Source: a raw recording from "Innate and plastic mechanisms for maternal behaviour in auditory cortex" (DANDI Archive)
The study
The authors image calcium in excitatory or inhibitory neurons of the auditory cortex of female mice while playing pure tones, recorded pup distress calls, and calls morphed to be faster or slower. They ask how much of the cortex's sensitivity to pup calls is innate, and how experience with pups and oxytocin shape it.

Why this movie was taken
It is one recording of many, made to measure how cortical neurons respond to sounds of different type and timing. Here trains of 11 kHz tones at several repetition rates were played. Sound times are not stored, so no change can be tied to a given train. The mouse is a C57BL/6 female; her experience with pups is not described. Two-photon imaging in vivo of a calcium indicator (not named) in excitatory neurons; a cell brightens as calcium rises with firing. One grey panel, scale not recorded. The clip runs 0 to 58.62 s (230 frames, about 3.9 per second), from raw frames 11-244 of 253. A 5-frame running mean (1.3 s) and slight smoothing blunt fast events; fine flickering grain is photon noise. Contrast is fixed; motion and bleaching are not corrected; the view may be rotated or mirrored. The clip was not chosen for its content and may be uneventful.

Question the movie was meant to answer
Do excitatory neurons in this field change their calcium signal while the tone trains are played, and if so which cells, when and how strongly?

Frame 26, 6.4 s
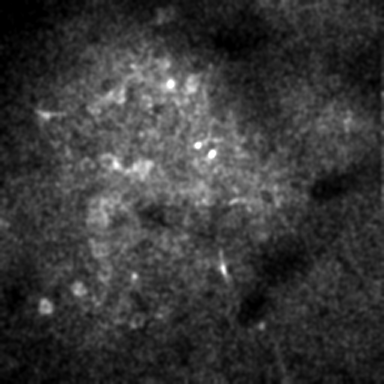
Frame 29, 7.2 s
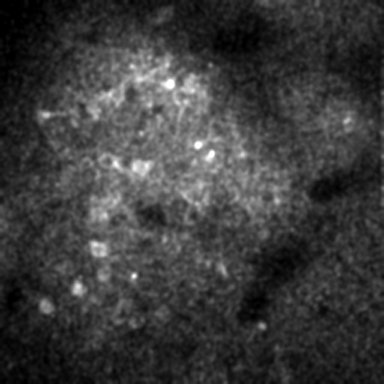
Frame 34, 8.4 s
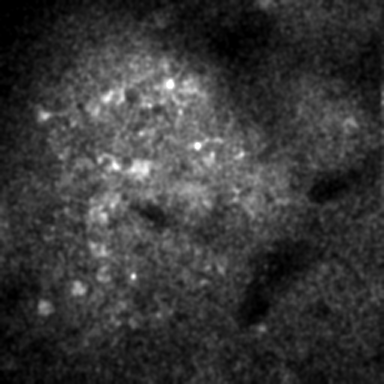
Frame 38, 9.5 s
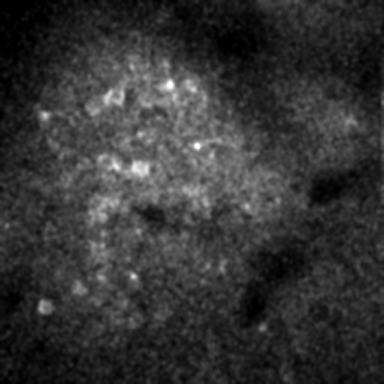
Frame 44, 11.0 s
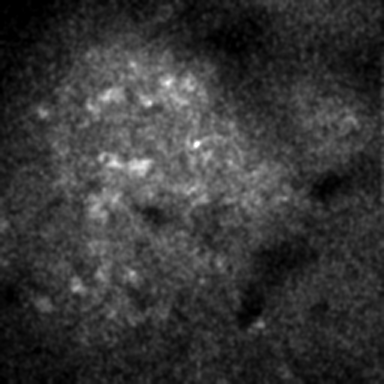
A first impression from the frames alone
The sixth slot looks like a return of the first, as if a five-step sequence repeats. Neuropil amplitude falls over successive slots (about 17, 14, 11 and 4%, then none clear), then is back to at least 10% and still rising. The last event again recruits the lower-left soma, the small spot beside the steady one and fine upper processes, and both events are preceded by the compact spot, spindle and short process. That trio starts near 5.9 s, and its second late flash starts near 56.8 s, about 51 s later, close to five slots. Inference: if trains of different repetition rate were played in a fixed order, slots 1 and 6 could be the same rate and the falling amplitudes could be rate tuning. Plain adaptation followed by recovery, or chance, would also fit. The trio's flash at 55.0 s has no early counterpart, which weakens the idea.

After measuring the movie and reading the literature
Sixth sound response resembles the first and second
Over six presumed sounds ten seconds apart, a patch of mouse auditory cortex brightened strongly for the first two, less for the next three and strongly again for the sixth, which resembled both the first and the second; a repeating list of five tone speeds fits, but one partial pass in one recording cannot prove it.

First, what counts against the idea. The sixth response is not specifically a return of the first: the second matches equally well, and slot 6 is nearer slot 1 than slot 2 in only 41 of 81 structures chosen without regard to slots. The order of sounds is not stored, each slot is one presentation, and the sixth is cut off. Mouse EV62, the only close comparison, falls from its start with no sixth-slot recovery.

What is seen: this patch of excitatory neurons and neurites brightens about every 10.2 s, near raw frames 40, 80 and 120, then weaker or later near 160, 200 and 240. Early amplitudes are 11.4, 11.7, 7.8, 2.4, 2.9 and 8.7%. None of 89 off-grid windows reaches 8.7%; slots 4 and 5 barely clear background. The spatial maps group slots 1, 2 and 6: slot 1 correlates .40 with slot 2 and .35 with slot 6, but .15-.16 with slots 3-5. That grouping ranks first of ten splits in four of four processings, including unregistered data, although rank alone is worth p=.1 at best. It is mostly a field-level effect: 62 of 81 structures share it before neuropil subtraction, 42 of 81 after, and 3 of 81 show it strictly.

Two supports fail. The lower-left soma is not time-locked. The spot, spindle and process flash 50.9 s apart, but before the inferred onset and with an off-grid extra. Spot and spindle also flash together off the grid in the pure-tone movie.

The record gives an independent clue: the session name ends 11kmtf_150_50_350_500_900. If those five numbers are onset intervals played in that order, slots 1 and 6 are both 150 ms and slot 2 is 50 ms, which fits the amplitudes and the {1,2,6} grouping. Order, meaning and mechanism are untested. Slot 3 is contaminated by movement, and response durations do not track the listed intervals.

I put fixed-order rate preference at 45%, habituation plus a boost at 30%, random order at 20%, movement at 5%. Averaging and excerpting blunt onsets and truncate slot 6 but cannot create the rhythm or return. The source paper could not be opened. The nearest paper opened, PMC2679037, already shows interval dependence in cat auditory cortex; what remains is a possible single-pass mouse example. The stimulus order file would decide.

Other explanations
1. Habituation over slots 1-5, then a boost at slot 6 by arousal or chance; about 30%. FOR: first five amplitudes mostly fall; EV62 falls from its start without return; habituation and stimulus-specific adaptation in auditory cortex are in print (PMC5767681, PMC12685297); the effect is largely field-wide, as a gain change would be. AGAINST: no longer rest precedes slot 6; the spatial grouping survives neuropil subtraction, though weakly.
2. Randomised order, slots 1, 2, 6 strong because of rate or chance; about 20%. FOR: no order stored; the grouping is {1,2,6}. AGAINST: only the neat fit to the file-name order.
3. Movement or arousal shaping the maps; about 5% as the whole account. FOR: shifts up to about 2 px at 3-11 and 21-31 s, dark surround brightens at 28-30 s, so slot 3 is contaminated; axial motion untested. AGAINST: unregistered data give the same grouping; little lateral motion in slots 4-6; dark-surround subtraction keeps slot 6 at 11.7% against 7.2 and 9.0% in slots 4-5, only narrowly over slot 5.
4. Trio as evidence of a repeat: rejected. Probably linked neurites active spontaneously; spot and spindle also flash together in the pure-tone movie, off this grid (raw about 774-777 and 842). Some pair near a multiple of 40 arises by chance in 12%; within a frame of 200 in 0.6%, but that spacing was chosen after the fact. A brief focus shift is not excluded.

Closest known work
Nearest opened: PMC2679037, interval-dependent responses of awake cat A1 units to click trains, 2-480 ms. Same: response depends on interval. Differs: cats, clicks, single units, averaged trials. Left as new: only a possible single-pass, field-level example in mouse with 11 kHz trains, not a new principle.
PMC7677212 (not opened; abstract in record only): the source; interval tuning for pup calls.
PMC3655960 (opened): awake rat click trains 8-256 Hz, randomly interleaved, 20 repeats; a warning about assuming order.
PMC5767681 (opened): habituation of mouse A1 calcium responses; supports the rival, on a different timescale.
PMC12685297 (opened): stimulus-specific adaptation and varying ensembles for the same sound in mouse auditory cortex.

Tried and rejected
Trio as evidence for the repeat: pulses precede the grid. Lower-left soma as participant: not time-locked. Slot 1-6 match as uniquely best: slot 2 ties. Widespread cell-specific preference: 42 of 81 after neuropil subtraction. First maps mixed pre-onset activity into slot 6 and were replaced. Noise-corrected correlations gave values above 1 and were discarded. Frames above half maximum 6, 5, 14, 4, 11, 3 (slot 6 truncated, slot 3 moving) do not follow the listed intervals. Other-movie repeat: none. Processing: saturation 0.02%, no steady bleaching trend; registration makes no difference. The 5-frame mean spreads and blunts onsets by about two frames and the excerpt truncates slot 6, but neither can create a ten-second rhythm or a return 50 s later; 8-bit display was inverted to raw units before measuring. Single-plane imaging leaves axial motion open.

